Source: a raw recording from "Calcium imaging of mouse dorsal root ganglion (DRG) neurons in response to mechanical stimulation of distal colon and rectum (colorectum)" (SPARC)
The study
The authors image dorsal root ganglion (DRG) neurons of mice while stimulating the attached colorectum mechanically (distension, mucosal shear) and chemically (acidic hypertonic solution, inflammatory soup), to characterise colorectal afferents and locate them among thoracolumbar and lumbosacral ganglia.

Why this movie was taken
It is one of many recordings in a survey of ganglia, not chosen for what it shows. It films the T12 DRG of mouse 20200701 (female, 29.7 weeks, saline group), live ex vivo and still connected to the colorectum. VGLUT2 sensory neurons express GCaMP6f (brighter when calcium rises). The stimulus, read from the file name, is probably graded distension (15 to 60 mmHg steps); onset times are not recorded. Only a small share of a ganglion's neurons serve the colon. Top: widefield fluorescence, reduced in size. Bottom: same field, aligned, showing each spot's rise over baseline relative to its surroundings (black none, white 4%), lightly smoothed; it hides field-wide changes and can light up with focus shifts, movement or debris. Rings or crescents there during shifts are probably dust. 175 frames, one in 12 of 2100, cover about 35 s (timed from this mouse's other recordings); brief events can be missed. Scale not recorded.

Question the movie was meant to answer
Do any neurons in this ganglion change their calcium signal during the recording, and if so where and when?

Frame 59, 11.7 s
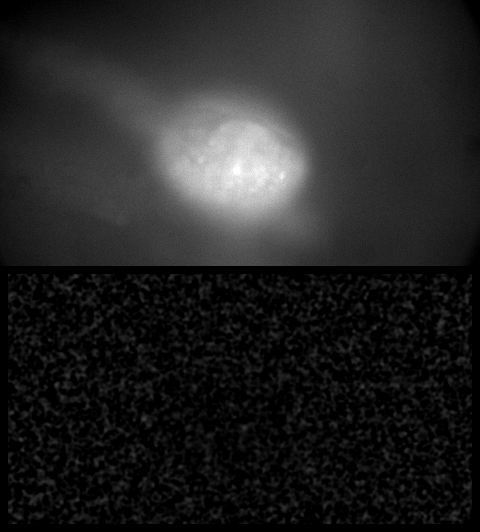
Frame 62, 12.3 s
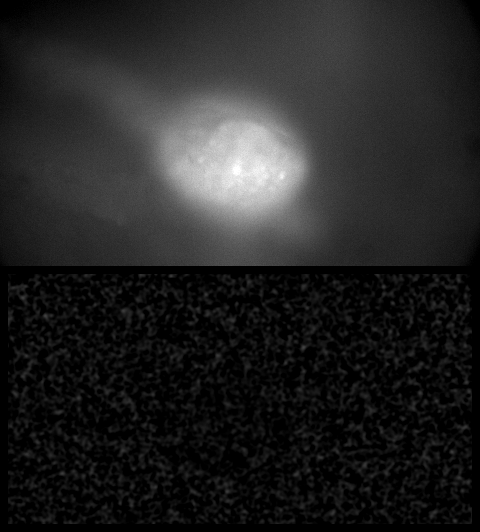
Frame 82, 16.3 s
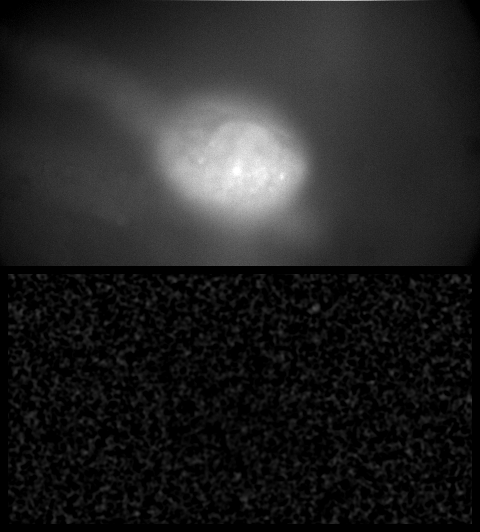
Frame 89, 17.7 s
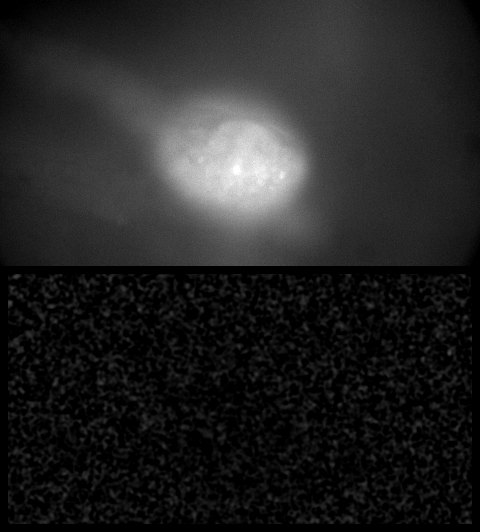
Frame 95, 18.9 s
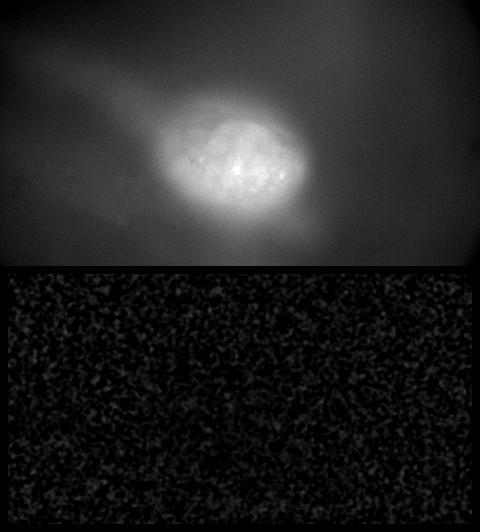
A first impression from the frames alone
One T12 neuron gives repeated brief calcium transients at one fixed place, with the largest ones late. Seen: a compact spot returns at the same site near 16.7, 19.5, 26.3, 31.0 and 31.6 s, doubtfully near 11.9 s, and perhaps again in the last two samples. Intervals are irregular. Peaks go from about 0.5% to just under 1% early, to about 1.5 to 2% at 26.3 s and 2% at 31.6 s, although weak rises occur in between. Known: a rise over a few tenths of a second with a slower fall suits a short burst of spikes reported by GCaMP6f. Inference: the cell either fires spontaneously in bursts, which is unusual for an otherwise silent ganglion, or is recruited more strongly as pressure climbs. Irregular short bursts are not what steady coding of a held stretch would give; contractions of the attached colon could drive them.

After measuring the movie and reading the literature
One sensory neuron flickers, most clearly late
In a mouse sensory ganglion still connected to the gut, one cell-sized spot brightened for about a second twice for certain and probably five times, most likely because a nerve cell fired one or a few impulses each time; what made it fire could not be tested.

Missing tests first: there is no pressure record, no unstimulated recording and no full-rate trace, so what drives this cell is untested. What follows is one site in one ganglion.

A T12 ganglion still wired to the colorectum contains a soma-sized spot that brightens at 11.9, 16.7, 19.5, 26.3 and 31.6 s, by 0.63, 0.72, 0.75, 1.40 and 1.34%. All five times the reader's account holds, including the doubtful one, but confidence differs. The two late events beat every control in the rise panel (maximum 0.91%) and 0 of 392 motion-corrected controls match the late maximum. The early three, scored apart, are unusual in pattern (0 of 392 for skew) but not in size (6 of 392 reach it).

Motion is the main threat. The first two events start two frames after sudden vertical steps, and the second ends as the step reverses. Against this, those steps run in opposite directions while both events go up; two similar steps produce nothing; and similar displacement elsewhere gives 0.26% against 1.20%. The third has no such step. During the last part the image flickers vertically, but the late peaks survive regression, whose predicted error stays within about 0.4%. A pull on the colon could also evoke true spikes together with motion.

The best reading is a neuron firing one or a few spikes at a time. Widths of 0.6 to 1.2 s resemble the authors' 1.31 s for single spikes, though their transients exceed 3.5%. The quick-rise, slow-fall shape cannot be judged here; one of the large events is about symmetric.

Two of the reader's premises change. The ganglion is not otherwise silent: three spots show longer rises beginning near 18, 21 and 25 s. And the suggested check in this mouse's other T12 movie is not independent: its drift matches at r=0.98, as expected from two planes filmed at once. The site is dark there (0.11% versus 1.33%), so the source is local in depth.

Stretch recruitment remains a guess: one neighbour starts with the large events, two decline, and onsets do not lock to 5 s (p=0.15).

Brief repeated peaks also occur in other movies of this set, though that count was not motion-corrected. Single-spike transients here, repeated stretch-evoked transients in colonic endings and spontaneous DRG transients are all in print. This is a real but ordinary cell, a new case of a known kind.

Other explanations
1. Firing unrelated to the colon (about 35%). For: no lock to two neighbours (detrended r -0.08, 0.02; 0.31 with the third); spontaneous DRG transients in about 10% of control neurons. Against: no secure event in the first 11 s. Needs an unstimulated recording. 
2. Motion or compression artefact: about 20% for the events at 60 and 84, under 5% for 132 and 158. For: 60 and 84 begin 2 frames after sudden vertical steps at 56 and 80; the site gains 0.68% and 1.38% across those steps and loses 0.95% at the return step at 88, where controls vary by SD 0.3%. Against: the steps at 56 and 80 go in opposite directions but both events are upward; similar steps at 23 and 48 change it by only -0.35 and +0.06%; similar displacement elsewhere gives a mean of 0.26% versus 1.20%. Real spikes caused by the same pull on the colon would look alike. From frame 123 on y flickers by about 0.5 px between frames, including near 129 and 157; regression removes this and the peaks remain.
3. Phasic response to 5 s pressure steps (about 15%): p=0.15, six onsets. 
4. Colon contractions (about 15%): untested. 
5. Two overlapping cells (about 5%): outlines at 132 and 158 differ, centroids agree. 
6. Debris or focus: unlikely; one fixed place and no jump in sharpness at the events. Rivals 1, 3 and 4 concern the cause and overlap with the best explanation.

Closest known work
Nearest: PMC7991386 (opened), same lab, ganglia and indicator, resolves single-spike transients. Left as new: only one T12 cell with sparse irregular events during presumed distension. PMC6513768 (opened in part): same method in L5-S1; transients follow single spikes up to 4 Hz. PMC3791392 (opened, passages): stretched mouse colon gives repeated calcium transients in rectal afferent endings, mean interval 2.8 s, with contraction blocked; endings, not somata, and lumbosacral. PMC11017743 (opened, passages): spontaneous transients in L4 DRG, about 10% of control neurons; in vivo, GCaMP6s.

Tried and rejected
Motion as the whole cause: rejected for the late events, not fully for 60 and 84. Noise: rejected for the late pair (0 of 392) and unlikely for the early set (0 of 392 on skew, but 6 of 392 on size). Lyr1 as a repeat trial: rejected, probably simultaneous. Locking to 5 s steps: not significant. Steady growth in size: not claimed; three small then two large. My earlier by-eye count of 2 of 5 other movies is replaced by the formal count. Could processing have made it? The rise panel clips negatives, smooths and high-passes, and its smoothing widens events, but the same peaks appear in the unaligned top panel after regression; both panels come from one compressed excerpt, so they are not independent. Keeping one frame in 12 can hide or merge events. Not possible here: the 2100-frame trace, pressure record, unstimulated recording.

